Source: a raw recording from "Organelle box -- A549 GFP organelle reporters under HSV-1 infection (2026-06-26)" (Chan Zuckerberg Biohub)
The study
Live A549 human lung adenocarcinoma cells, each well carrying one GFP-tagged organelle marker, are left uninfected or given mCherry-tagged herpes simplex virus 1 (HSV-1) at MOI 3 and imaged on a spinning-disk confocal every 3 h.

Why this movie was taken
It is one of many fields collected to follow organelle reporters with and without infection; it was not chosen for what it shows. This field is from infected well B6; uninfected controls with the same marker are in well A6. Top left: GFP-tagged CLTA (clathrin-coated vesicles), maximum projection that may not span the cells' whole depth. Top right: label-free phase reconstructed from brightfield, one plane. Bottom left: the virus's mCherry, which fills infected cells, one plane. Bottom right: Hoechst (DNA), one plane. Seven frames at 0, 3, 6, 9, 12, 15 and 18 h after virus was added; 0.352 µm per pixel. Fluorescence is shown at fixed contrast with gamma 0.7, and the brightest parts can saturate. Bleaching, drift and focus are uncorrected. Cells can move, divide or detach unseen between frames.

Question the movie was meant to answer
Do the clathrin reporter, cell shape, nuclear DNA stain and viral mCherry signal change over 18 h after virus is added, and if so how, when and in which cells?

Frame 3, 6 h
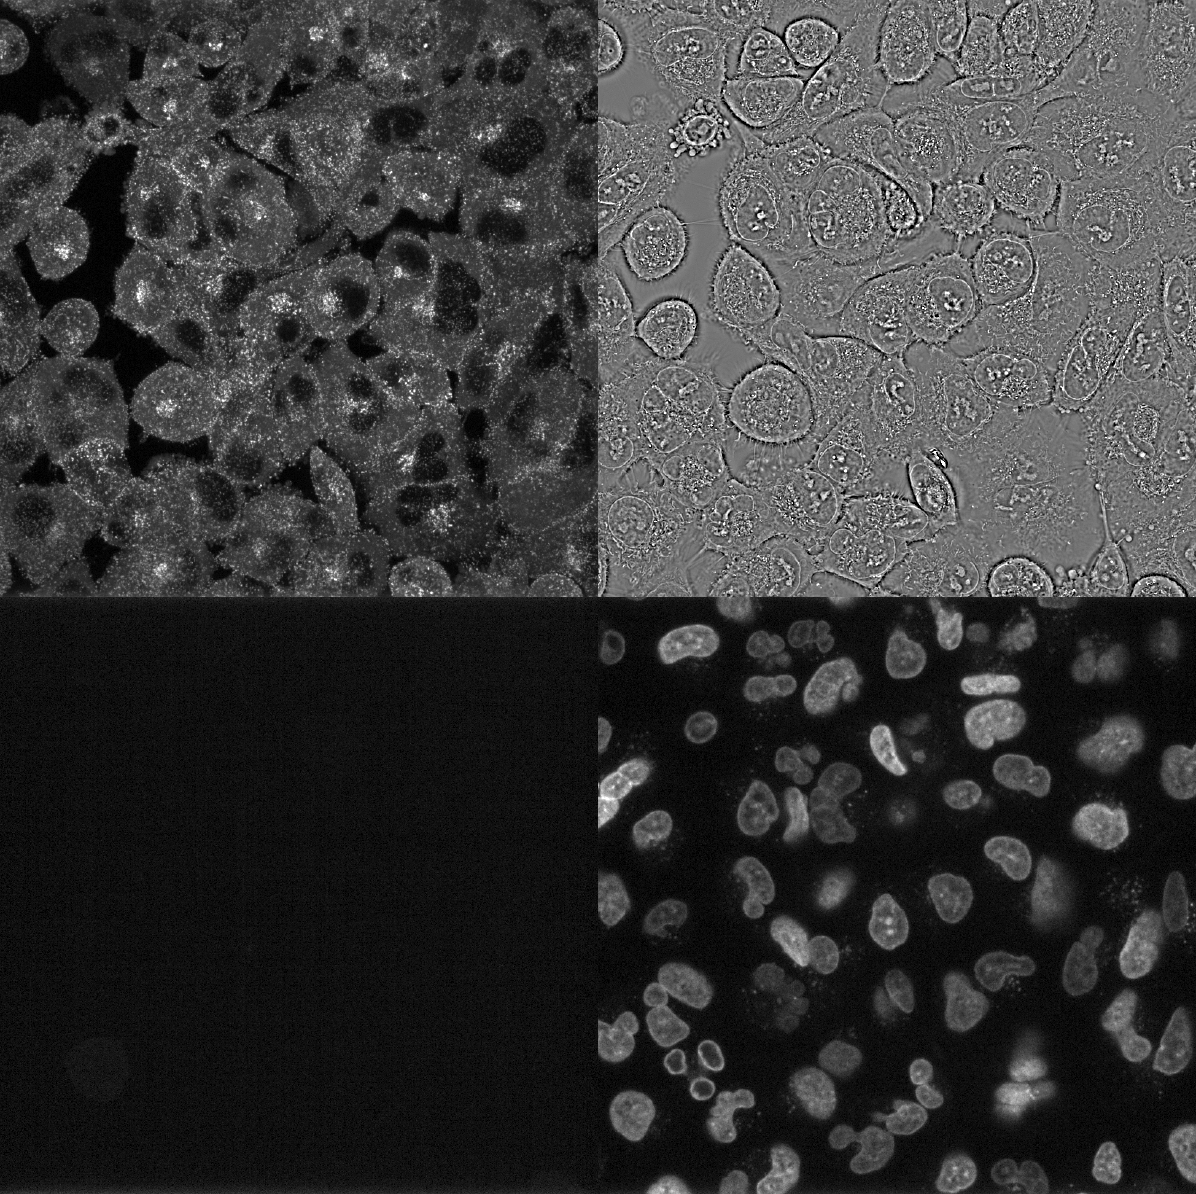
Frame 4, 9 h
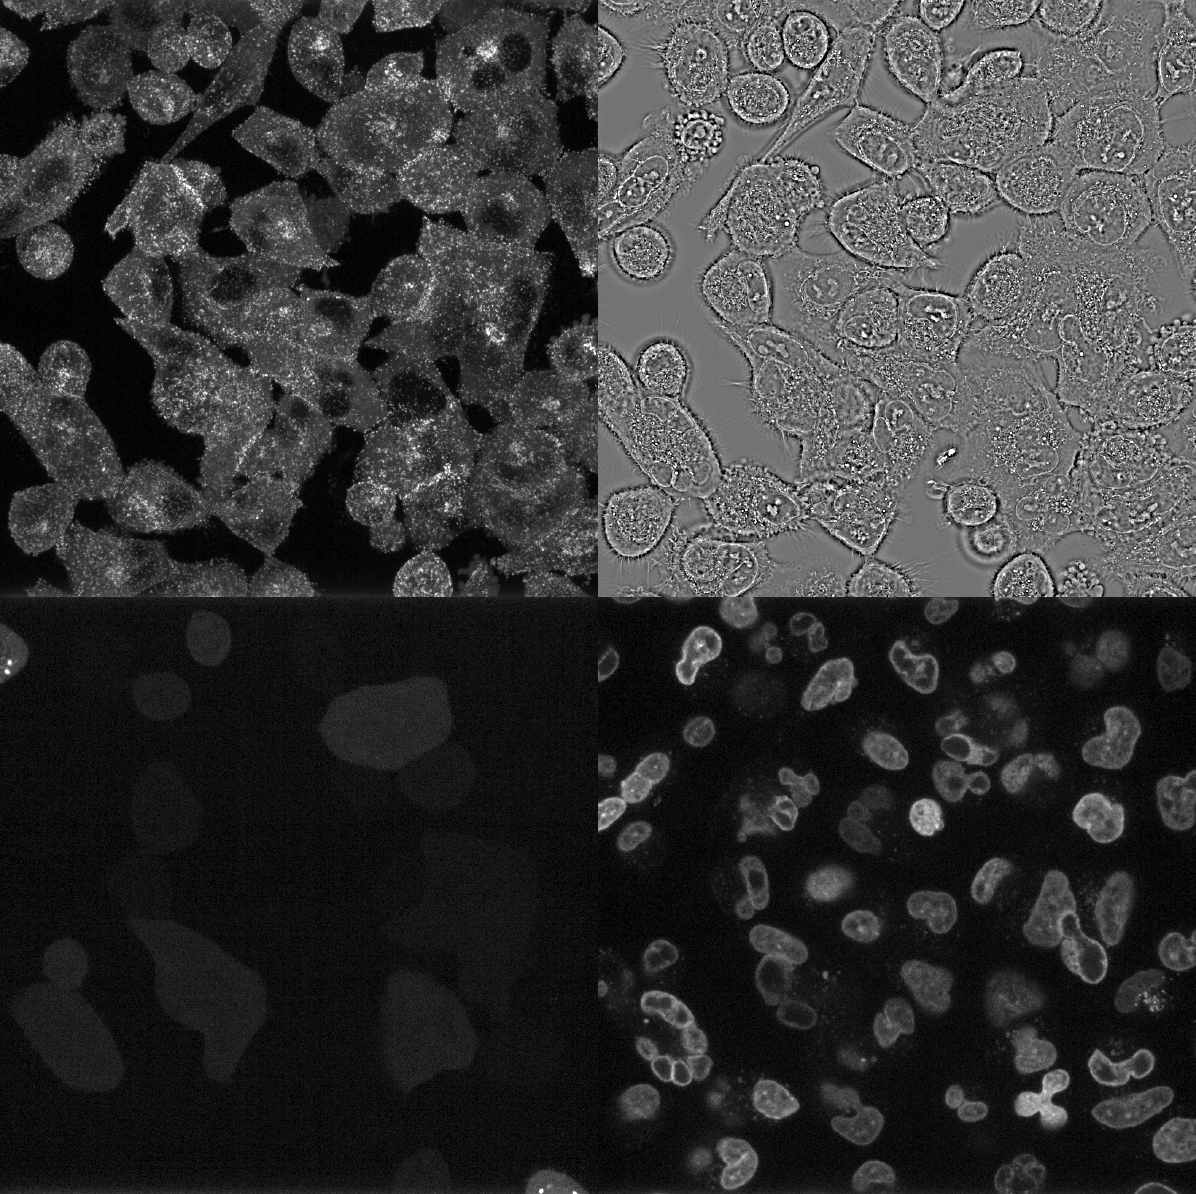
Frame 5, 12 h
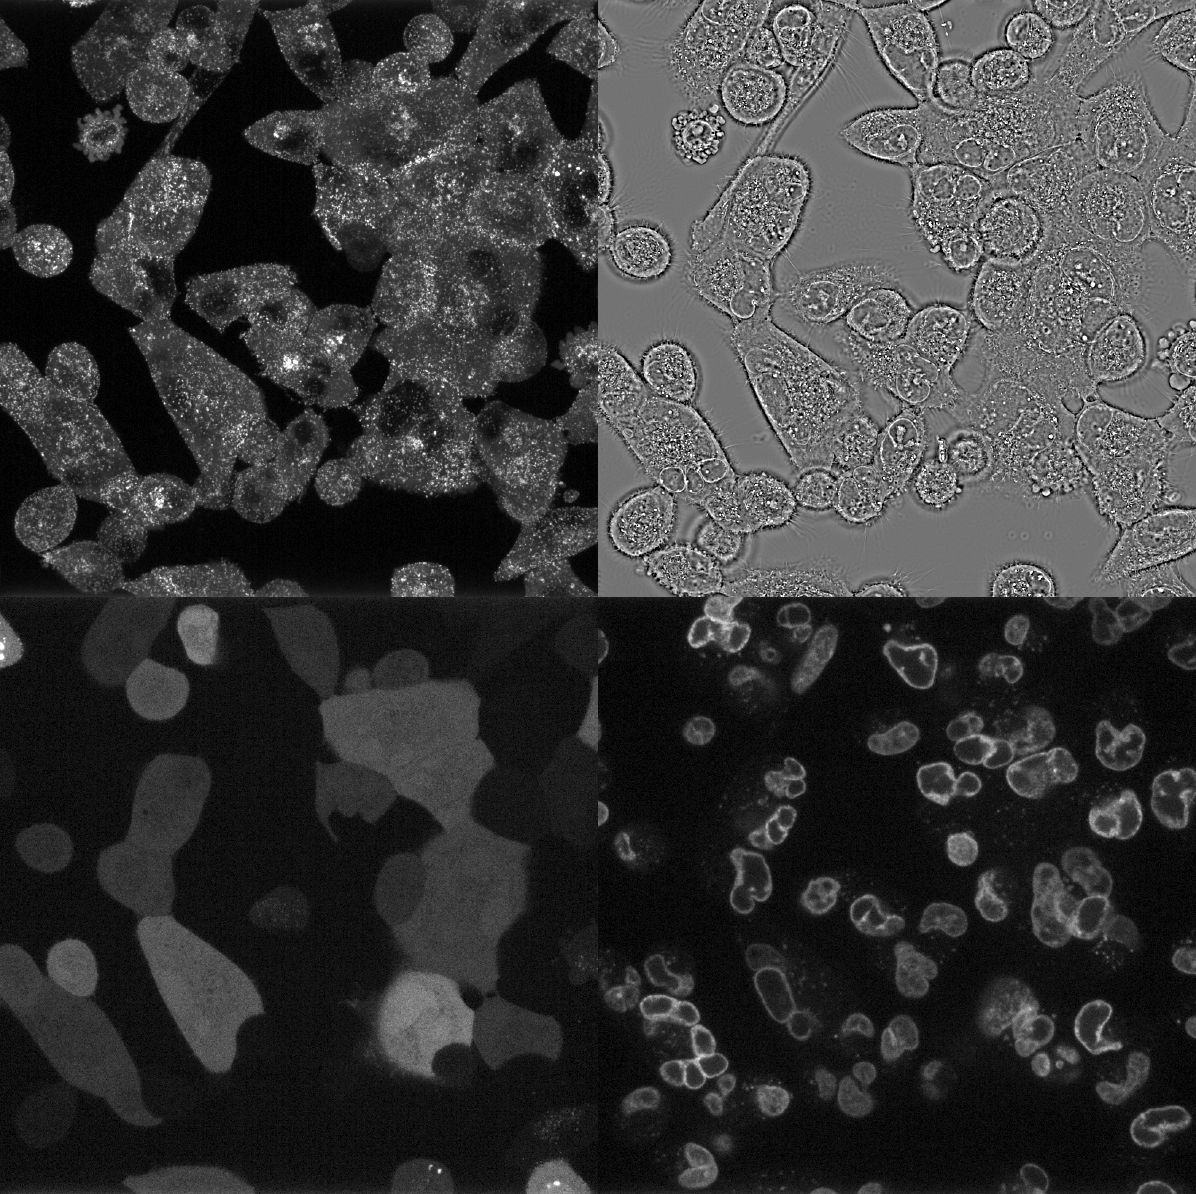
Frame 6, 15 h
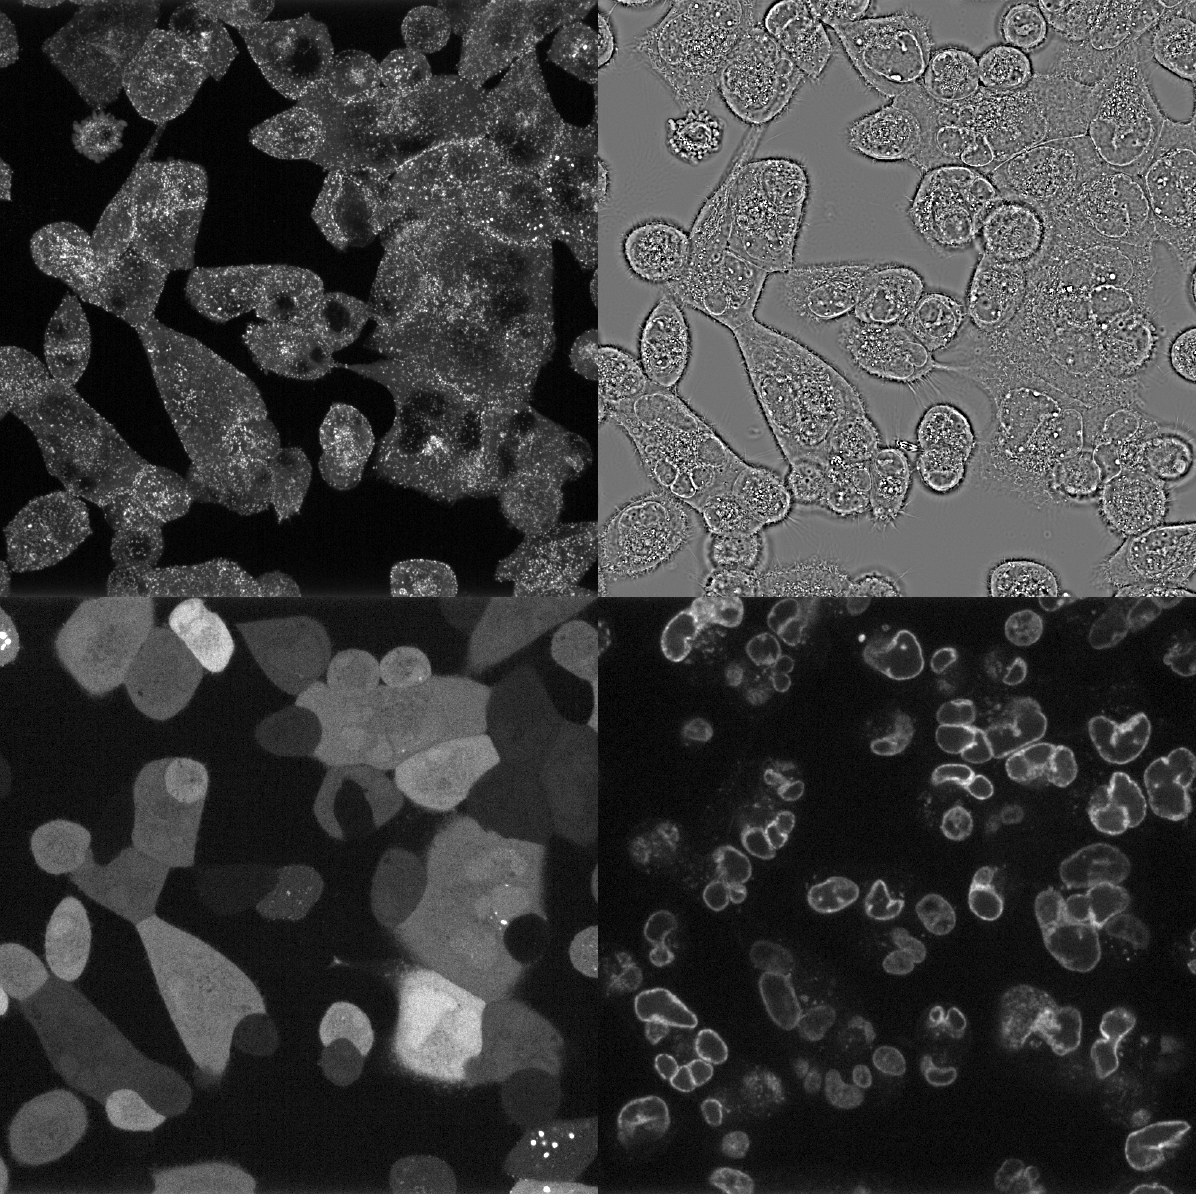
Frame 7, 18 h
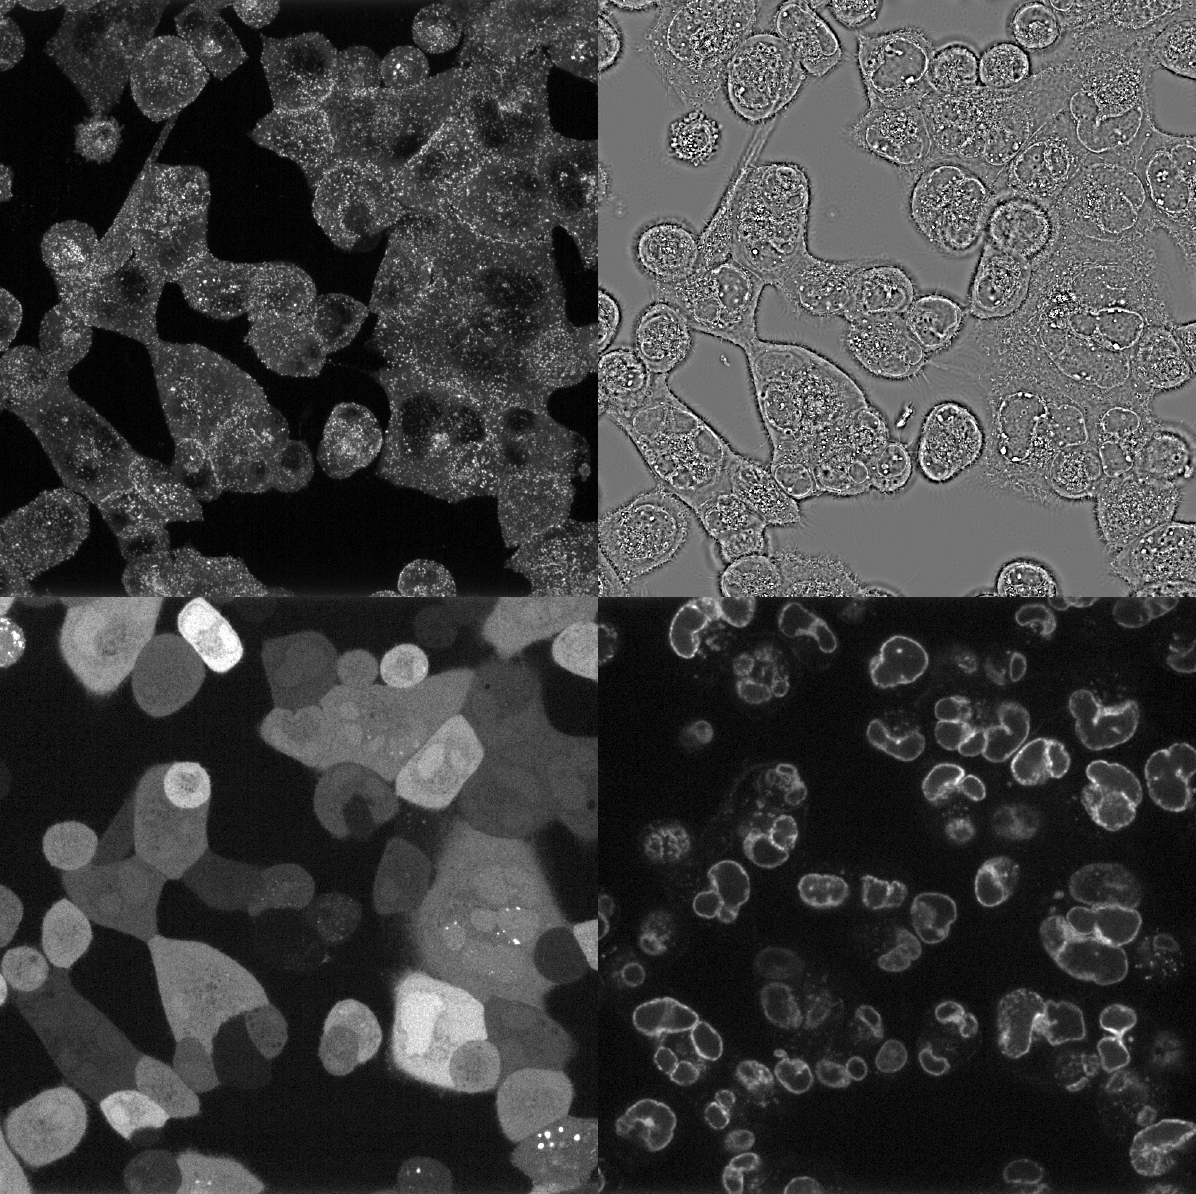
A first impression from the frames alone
Early leaders in reporter expression end as middling cells and are overtaken by later ones. Seen: at 9 h the smooth oval cell of the upper island is among the brightest in the field, and the lower-left multinucleate cell was the site of the first clear mCherry at 6 h. By 15-18 h both are far dimmer than the lower-right cell and the cell on the upper island's lower border, neither of which led at 9 h. Both early leaders are large bodies that contain several nuclei late. Inference: onset time does not set final reporter level. Large or multinucleate cells may dilute the protein by spreading or fusing, or late viral gene expression may plateau early in them. One optical plane also favours thick compact cells, so height could explain part of the reversal.

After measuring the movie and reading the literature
Early viral glow only partly predicts final brightness
In four films of herpes-infected cells, 12 of the 16 bodies ranked brightest at 9 hours were still above their field's middle at 18 hours, but the eight tracked as first to glow ended no brighter than the rest, and one of them almost stopped brightening.

What could not be tested comes first. Dilution needs whole-cell mCherry totals and a fusion-defective virus; cell height needs a z-stack. The movies offer one mCherry slice every 3 h, so causes below are inferred.

The overtaking is partly real. The lower-left multinucleate body, first clear interior positive at 6 h, reads 27, 74, 82, 88 (x1000) at 9, 12, 15, 18 h and ends last of 13 tracked cells. The lower-right cell goes 27 to 684, and the upper island's border cell 14 to 385, passing the upper-island cell (45 to 343). Moving the boxes does not undo this. But lower-left and lower-right were equal at 9 h, the upper-island cell ended fifth, and a top-edge cell that tied the 9 h lead finished first.

Across four infected fields (45 hand-tracked bodies, two wells), 9 h brightness predicts 18 h brightness moderately: within-field r 0.54, permutation p=0.0002; 12 of 16 top-third bodies stayed above the field median; 152 of 205 separated pairs kept order and 53 reversed. Against this, field B6_6 shows none (0.09), the main field is not significant alone (0.39), and brightness times area is weaker in the 17 cleanest outlines (0.38, p=0.13). Onset itself did worse: the eight tracked bodies already positive at 6 h ended no brighter than 37 others (mean rank 0.53 vs 0.49, p=0.36). That favours the first reader's statement that onset does not set final level, although eight bodies, an incomplete set, cannot prove independence.

Dilution is poorly supported as the general cause. The lower-left body probably arose by fusion between 6 and 9 h (about three plus three nuclei become about six; a check, one event, inferred), yet its level tripled meanwhile, and its later in-plane total stalls (771, 833, 725) without area growth. Eleven bodies judged to hold at least four nuclear profiles end at 0.237 against 0.275 for 34 others (p=0.56); area shows only a weak negative trend. A stalled reporter programme describes that body better; its cause is unknown. Cell height could explain the small upper-island reversal but hardly an eightfold gap, since the lower-left nuclei are sharp in the plane.

No paper accompanies the record. The general point is in print: onset 'is not always indicative of the levels of expression', though the two correlate (PMC5671993); relative HSV-1 mCherry level is mostly kept, with some switching (PMC5161387); timing and rate vary between cells (PMC6570482). Only the null comparison by nuclear number was not found in print. I score it low.

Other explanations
1. Dilution by spreading or fusion. Not tested decisively: needs whole-cell totals and a fusion-defective virus, neither available. For: at 6 h mCherry fills a small cell with about three nuclei beside an mCherry-negative one with about three; at 9 h one positive body holds about six. Fusion is inferred from two frames, n=1. Against: LL's level rose about 3x over that interval and its later plateau came without area growth. Eleven bodies I judged (unblinded) to have at least 4 nuclear profiles end at median 0.237 vs 0.275 for 34 others (p=0.56), with fold rise 7.2 vs 6.5 (p=0.76). Area vs final level rho -0.16 (p=0.30; -0.21, p=0.27 in 30 stable outlines), a weak negative trend that does not exclude a small effect. LR, BR, bigR and bigTop are large and bright. General rule 0.1; contribution in LL before 9 h 0.5.
2. Thickness or focal plane. Cannot be tested: only one mCherry slice. For: LR has an out-of-focus halo and a blurred nucleus. In-plane level times area is a weaker predictor in 17 stable non-edge bodies (rho 0.38, p=0.13; level alone 0.70), so the amount-based relation is not secured; in 30 bodies including edge ones it is 0.57 (p=0.001). Against for LL: its nuclei are crisp in the same plane and the gap to LR is about eightfold. 0.1 as main cause for LL; 0.35 contributor to UP/UPb.
3. Reporter plateau in LL. Seen in-plane: 12-18 h fold 1.19, third lowest of 45 (median 1.70). Not a feature of multinucleate bodies (1.70 vs 1.71, p=0.44). 0.6 for LL.
4. Saturation or gamma: rejected.
5. Regression to the mean and choosing striking cells: contributes (topLong tied the lead and finished first).

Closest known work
Nearest: PMC5671993 (2017; passages opened): 'While the onset of expression is not always indicative of the levels of expression, there is a correlation between the two parameters' (Supplementary Figure 3, not viewable). Same point for HSV-1 mCherry reporters; differs in its culture conditions and cells.
PMC5161387 (Cohen & Kobiler 2016; passages opened): single Vero cells to 16-18 h; relative mCherry level mostly kept; at MOI 100 fewer than 10% switch between extreme groups, less clear at MOI 10; some cells leave the focal plane. Same measurement; higher MOI.
PMC6570482 (2019; passages opened): fibroblasts vary in timing and in rate of infection progression.
PMC10901367 (2024; passages opened): early-reporter onset weakly predicts late-reporter onset (R2 about 0.22); timing, not level.
PMC12153267 (search abstract only): late-protein level and progeny yield.
Left as new: only the stratification by nuclear number in A549 multinucleate bodies, which gave a null result; none of three syncytium searches returned such a comparison.

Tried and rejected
Automatic segmentation and linking was dropped because bodies fragment at 9 h. Tracks were placed by hand, unblinded, and ambiguous bodies omitted, which may favour stable, distinct cells. Flood-filled areas sometimes merge neighbours (UPb, smLL at 9 h). A GFP thickness proxy was rejected: boxes fall on nuclei or puncta and it is a maximum projection. Subsets for rho 9-18 h: non-edge 0.60, without main movie 0.67, 9 h >0.010 0.50, >0.025 0.37.

Data handling: the mCherry is a single slice, not a projection or average, so projection cannot create the reversals; the slice can distort levels when cells round up or move. The 3 h spacing blurs onset and hides fusion. Gamma was undone and no boxed ROI was saturated; 8-bit rounding and the black point limit 6 h values most.

